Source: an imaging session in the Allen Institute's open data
# Minutes-long glutamate flares and shifting inputs on one visual cortex neuron

At a typical synapse on this neuron, glutamate arrives as a flash about 26 milliseconds wide. At one spot on an upper dendrite, some three quarters of an hour into the session, the flashes gave way to surges. At their height, for half a minute, these were more than ten times as long and recurred every four to eight seconds. A site 2 µm away carried on as before. Ten minutes later the spot was ordinary again. Five other sites went through milder episodes of this kind, each on its own schedule.

These local flares are the surprise of the recording. Around them, the neuron's inputs kept a steady division of labour. A handful carried most of the visual signal. Many more followed the brain jitter that betrays the animal's movements, in two opposing groups, and the group that favoured stillness began to quieten just before the movement could be detected.

## The neuron and the experiment

A cortical pyramidal neuron receives thousands of excitatory synapses. Each releases glutamate, with some probability, when its parent axon fires. The glutamate then diffuses away and is taken up, largely by astrocytes. Measuring it on the dendrites shows what a neuron is being told, one contact at a time, before the cell adds anything up.

This neuron lay in the primary visual cortex of an awake, four-month-old male mouse, head-fixed on a running disc. It carried the fast glutamate sensor iGluSnFR4f. A two-photon microscope followed pieces of its dendritic tree in two planes at once for about 73 minutes, visiting each spot roughly 50 to 210 times a second. The lower plane, at a nominal depth of 114 µm, held the cell body and the branches around it. The upper plane, at 52 µm, held what are probably its apical branches. Depth and shape suggest a layer 2/3 pyramidal cell.

There were 106 active glutamate sites, 60 above and 46 below. Each is probably one synapse or a few very close ones. The median site produced 0.42 clearly detectable events per second, with a range of 0.14 to 1.7, and the two planes were alike in this. Small events escape detection, so these rates are lower bounds. A red calcium sensor was meant to report the neuron's firing, but the cell body showed no calcium transients. The cell may have been silent or the sensor may have failed, so everything here concerns input.

The mouse viewed a visual mismatch protocol, in which a repeated stimulus is occasionally replaced by a different one. No record of stimulus times, running or pupil size was available. The synapses themselves, however, reveal the outline of the programme. They followed a 700 ms cycle for the first 39 minutes: about six minutes of varied stimuli, 26.5 minutes dominated by one stimulus, and then the first sequence again. The stimuli were presumably gratings separated by blank gaps, and those shown afterwards are unknown. This schedule is an inference, and it gives neither orientations nor true response latencies.

## Single sites flare for minutes

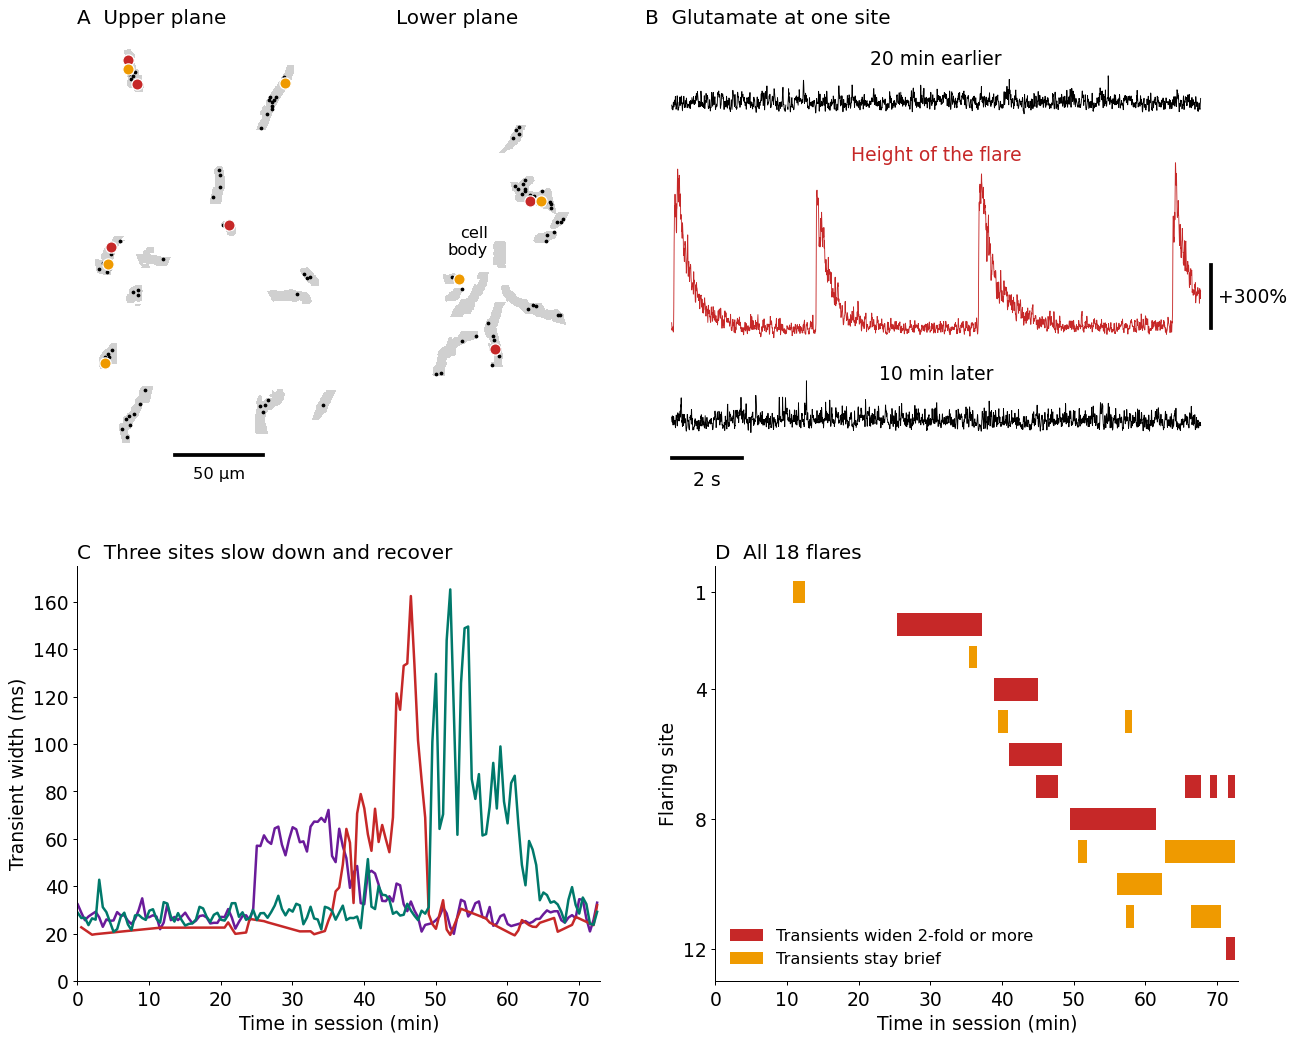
*A: imaged dendrite (grey) and glutamate sites (dots), with flaring sites coloured as in D. B: the most striking flare. C: typical transient width at half height for three sites. D: the timing of every flare.*

Twelve of the 106 sites flared, meaning that their glutamate fluctuations stayed above 2.5 times their usual size for at least a minute. The 18 episodes lasted from 1 to 12 minutes. The count depends on where the line is drawn: 27 sites passed a twofold threshold and 10 a threefold one.

At six of the twelve sites, the events stayed brief but were somewhat larger and came two to six times as often. The parent axon may simply have fired more, and two of these episodes began just as a new stimulus block appeared to start.

At the other six, the events changed shape. Their width at half height grew from 26–32 ms to 64–90 ms, and their peaks grew 1.4- to 2.2-fold. Greater size does not explain the greater width, because events of similar height were still up to about twice as wide inside a flare as outside. In the extreme case, six successive surges rose roughly 450–850% above resting fluorescence and were 280–480 ms wide. Four of these six sites recovered, to widths of 23–33 ms. The other two were still affected when the session ended.

Flares were very local. While a site ran at about three times its usual level, its nearest neighbour, typically 3 µm away, stayed at its own usual level. The brain moved no more than usual during flares, and a change in arousal or illumination should have affected neighbours together. The tissue did drift about 10 µm in depth, and the microscope's tracking lapsed near 10 and 40 minutes, close to the start of a few flares. A shift of focus could make events look larger, but it should not lengthen them.

This sensor decays in about 26 ms after a single spike (Nature Methods, 2025, the paper introducing iGluSnFR4), so the long tails suggest that glutamate itself lingered or kept arriving. Failed uptake alone is an unlikely cause. Blocking glutamate transporters slows such signals over wide areas, but in simulations it has little effect within a micrometre of a synapse, where diffusion does the clearing (Armbruster, Dulla and Diamond, eLife, 2020).

The slow events may not even come from the usual terminal. The centre of the signal shifted by as much as 0.2–1.1 µm during the slow flares. At the site where the two sources were easiest to tell apart, the usual input kept its 27 ms flashes while slow events appeared about 1 µm away. My guess is that a nearby terminal went through a spell of prolonged release, or that its glutamate became trapped in a confined space against the dendrite.

Flares may not be normal physiology. None of the slow ones began in the first third of the session, and overall fluorescence faded by 23–30% from start to finish. Accumulated light exposure is therefore a serious candidate for the trigger, although the stimuli also changed over that time. Recovery argues against permanent damage. Whatever the cause, the glutamate signal at one spot could grow severalfold and subside again within a quarter of an hour.

## Seven sites carry most of the visual signal

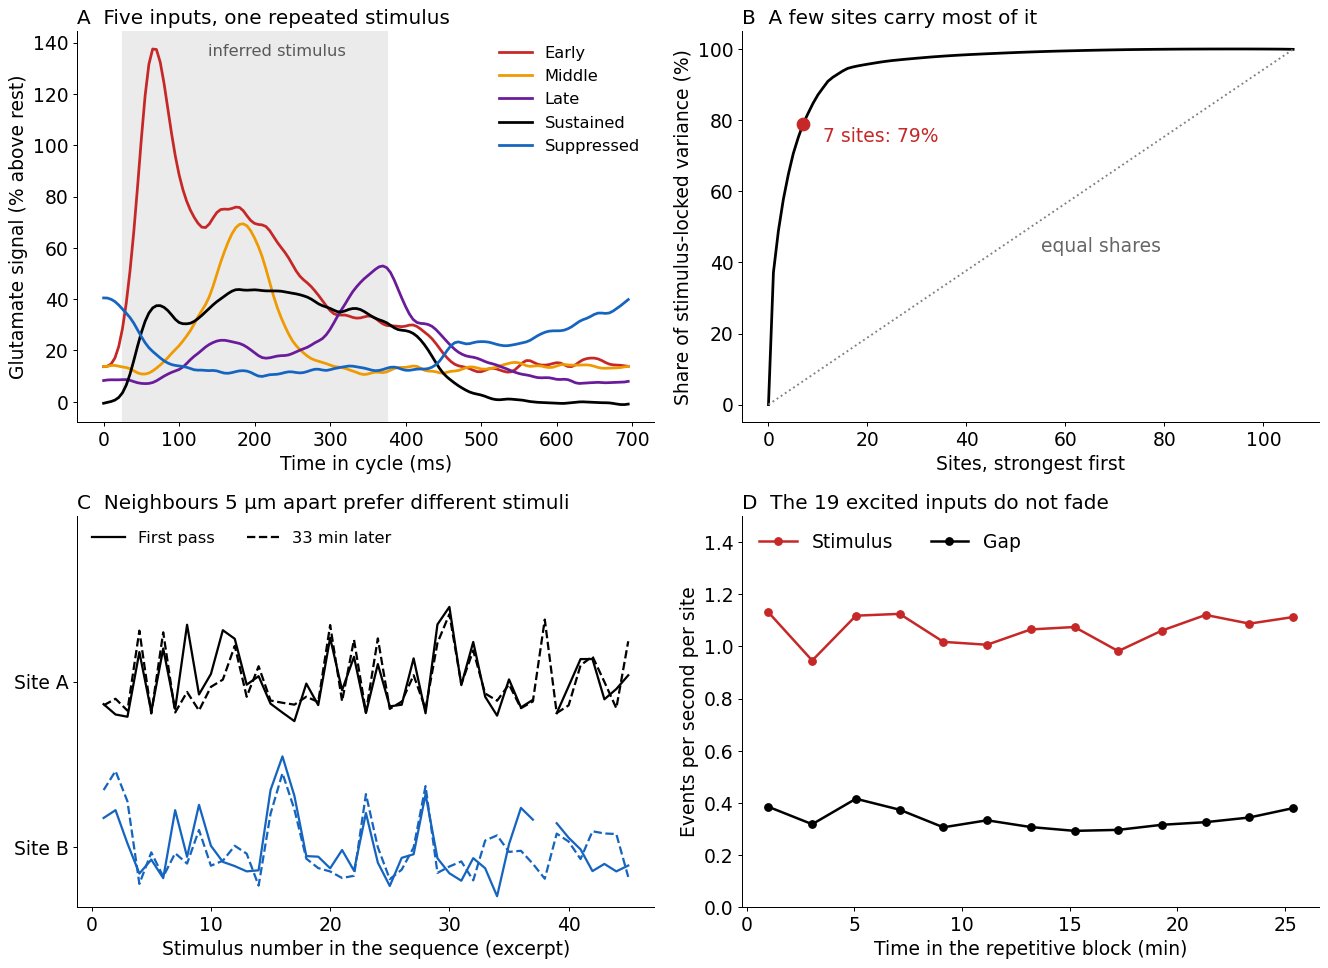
*A: average responses of five sites to the repeated stimulus. Shading marks the inferred response window, and time zero is arbitrary. B: cumulative share of the stimulus-locked signal. C: two neighbours during two passes through the varied sequence, each scaled to its own variability. D: event rates through the repetitive block, in two-minute averages.*

Across roughly 2,270 cycles of the repetitive block, 70 of the 106 sites followed the rhythm detectably, and 43 did so in their large events alone. None passed the same test in an equally long later stretch without the rhythm.

For most of them the modulation was tiny. The average cycle explained 0.2% of the moment-to-moment variance at the median responsive site, against 26% at the best. Seven sites supplied 79% of all the stimulus-locked variance. The seven strongest in the first half of the block still supplied 76% in the second half. The faintest modulations could be stray glutamate from nearby synapses onto other cells.

The strong inputs divided the stimulus period among themselves. One peaked at its start, another 120 ms later and a third about 300 ms later, while a fourth stayed active throughout. The first three kept this order when the stimuli varied. It may therefore reflect different delays in their parent cells, although the bars of a grating crossing their receptive fields in turn could also contribute.

Other inputs ran the opposite way. Nineteen sites produced more events during the stimulus than during the gap, and 16 produced fewer. The parent cells of those 16 were probably inhibited by the stimulus or excited by its disappearance. Summed over sites, the event rate rose by only 23% in the lower plane and 8% in the upper. Thirteen of the 16 suppressed sites were in the upper plane, an imbalance that could be chance (p = 0.15).

## Preferences hold for half an hour, and neighbours can disagree

When the varied sequence returned after 33 minutes, ten sites reproduced their earlier pattern of strong and weak responses, stimulus by stimulus. Their correlations between passes ranged from 0.17 to 0.70, against a median of 0.02 for the rest. Only one site clearly reproduced its activity in the gaps, which supports the assignment of stimulus and gap. With just two passes, weakly selective inputs will have been missed.

Position on the tree did not guarantee a shared preference. The most reliable input and a site 4.6 µm from it tended to prefer opposite stimuli, with a correlation of −0.43 across passes. Its closest match, at +0.57, lay in the other plane, near the cell body. These are only examples, but they agree with earlier reports that tuning in mouse visual cortex is intermingled over micrometre distances. The preference most likely belongs to the presynaptic cell, and axons with different preferences end side by side.

## After the first minute, repetition does not wear the inputs down

The 19 excited inputs responded as strongly after 26 minutes of repetition as near the beginning. Their summed response in the last five minutes was 1.09 times that in the first five, which is not a reliable change. Some did adapt at the outset. Within about a minute, the glutamate response of the most reliable input fell to a third of its size during the first ten stimuli, and that of its closest match fell by more than half. Several other strong inputs showed no such drop. This is a single transition, but it suggests that adaptation here takes tens of seconds and then levels off. The gaps may give terminals and their parent cells enough time to recover.

The rare substitute stimuli can be glimpsed only indirectly. On 26 cycles, a trio of sites that preferred other stimuli became strongly active. Chance alone could supply about 15 such cycles, but independent sites confirmed that something had changed. The most reliable input fell from 3.6 to 0.7 events per second, and another rose from 1.6 to 4.0. The pattern of changes across the other 103 sites resembled the pattern for trio-preferred stimuli in the varied blocks (correlation 0.61).

Those 103 sites showed no overall increase, with 0.56 events per second against the usual 0.59. A probable change of stimulus thus altered which inputs were active, much as ordinary tuning predicts, with no sign of a large, broadcast surprise signal. Omissions, substitutes that the trio ignored, and extra responses to rarity at individual synapses could not be tested.

## Movement swaps one set of inputs for another

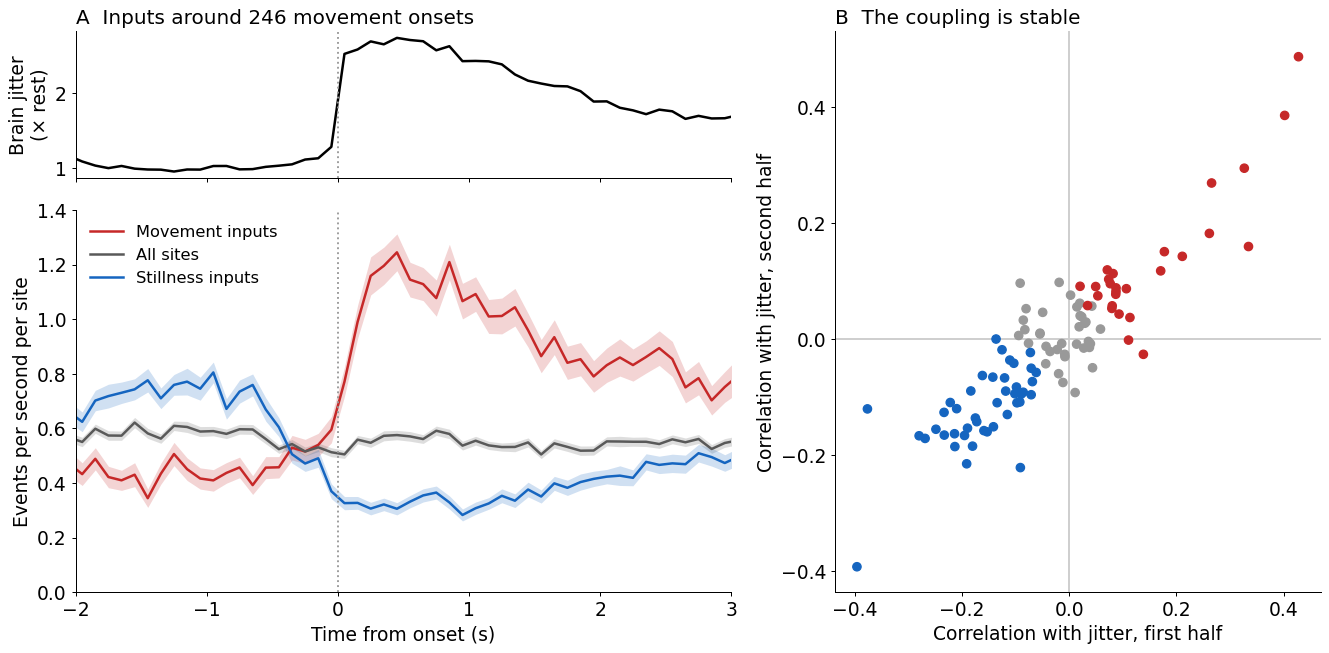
*A: brain jitter and input rates around movement onsets, with standard errors. Zero marks the steep rise in jitter. The groups were defined in one half of the session and measured in the other. B: each site's coupling to jitter in the two halves. Coloured sites are significant over the whole session.*

The brain shifts slightly when a mouse runs or fidgets, and this jitter serves here as a stand-in for movement. It cannot tell running from grooming, or movement from the arousal that accompanies it.

Twenty-seven sites became more active with jitter and 43 became less active. Most effects were modest, but each site's coupling was stable, with a correlation of 0.89 between the two halves of the session. Among the clearest cases in the first half, 13 movement inputs went on to more than double their rate in the second half, from 0.42 events per second in the stillest quarter of the time to 0.93 in the most agitated quarter. Thirty-two stillness inputs fell from 0.64 to 0.35. The average over all sites was about 0.55 in both states.

Movement therefore changed the source of this neuron's excitation while leaving the number of detected events nearly constant. The two kinds of input were intermingled, with no detectable clustering along branches. A site's coupling to movement was also unrelated to the strength of its visual response.

Tissue motion can create false signals, and it may contribute here. But the fields dimmed by only 1–3% during movement, and 64 of the 70 sites kept their coupling after allowing for measured displacement in all three dimensions. Movement is known from other work to engage mouse visual cortex widely, in part through acetylcholine. The likeliest reading is that this neuron samples presynaptic populations that such a change of state pushes in opposite directions. Their identity is unknown.

## The stillness inputs withdraw first

Around 246 movement onsets, the two groups did not switch together. The stillness inputs were halfway through their decline about 0.36 seconds before the jitter rose steeply. The movement inputs reached half of their rise 0.06 seconds after that steep onset. In between, the total event rate dipped by about a tenth.

Most of this lead reflects movements that build up gradually, and it shrinks as fainter jitter is counted as the start. In the 73 onsets with no hint of earlier jitter, it was about 0.1 seconds, which is the safer figure. Even there, the stillness inputs fell from 0.66 to 0.52 events per second during the preceding 0.4 seconds, a drop that image motion is unlikely to have caused.

One interpretation is that the cortex leaves its resting state as a movement is prepared, and receives a second set of signals once the movement is under way. Whisking or other small actions may precede any brain displacement, however, so the lead is not proof that these inputs anticipate behaviour.

## Two pairs of sites seem to share an axon

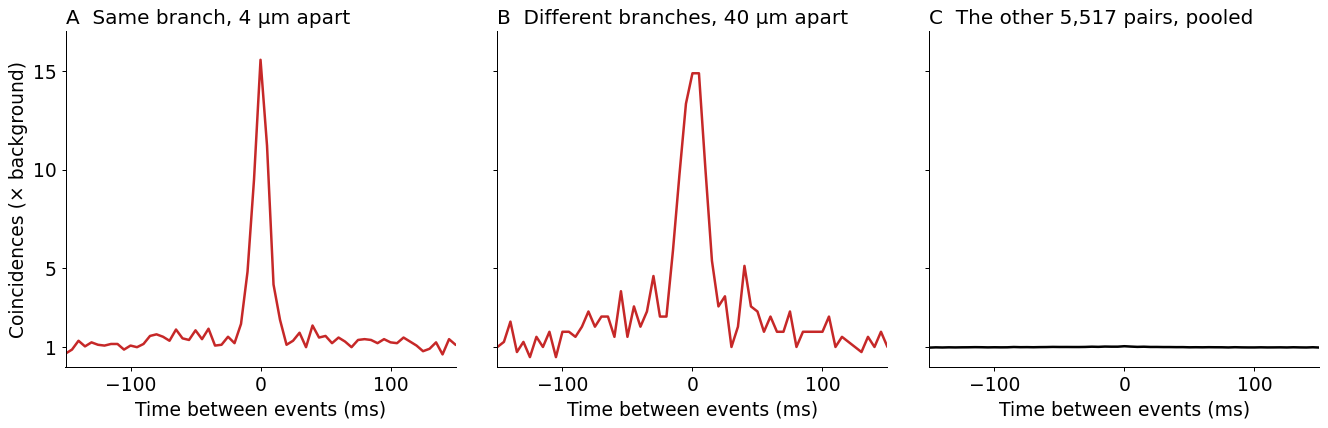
*How often events at two sites coincide, relative to delays of 200–300 ms. A value of one means no excess.*

Apart from stimulus and movement, the inputs were close to independent. With the average stimulus response set aside, the mean correlation between two sites' second-by-second event counts was 0.006. The strongest shared pattern held only 3.7% of the variance, against 1.3% by chance, and it largely tracked movement (correlation 0.67).

Two of the 5,519 pairs separated by at least 3 µm stood far apart from the rest. In one, 4 µm apart on an upper dendrite, 49% of the events at one site were matched within 10 ms at the other. Only 8% were matched when the comparison was offset by about 50 ms. In the second pair, 40 µm apart on different branches near the cell body, the figures were 21% and 4%. Both partnerships held in each half of the session and while the brain was still. Seventeen other pairs had a significant but much smaller excess, of about 5% of events or less.

The simplest explanation is one axon making two contacts, each of which sometimes fails to release or to be detected. The distant pair is the cleaner case, since glutamate is very unlikely to spread 40 µm in that time. The close pair differed in their average visual responses, so at least one of those sites probably hears a second axon too. Two tightly synchronised presynaptic cells remain an alternative.

Being neighbours conferred little otherwise. Sites 3–10 µm apart on the same piece of dendrite were slightly more correlated than average, at 0.013, but the difference was no longer reliable without that one close pair.

## What this neuron suggests

This is one cell in one mouse, seen through a small sample of its synapses that favours the active ones. Glutamate signals also say nothing about how strongly the neuron responds to each contact. Within those limits, its total detected input was far steadier than its parts. A stimulus, a probable change of stimulus and a movement each turned some inputs up and others down. If the neuron distinguishes these situations, it probably does so through the differing strengths and positions of its synapses, or through inhibition, which was invisible here. Whether flares belong to the normal life of those synapses is open. Repeating the recording with less light would be the first test.

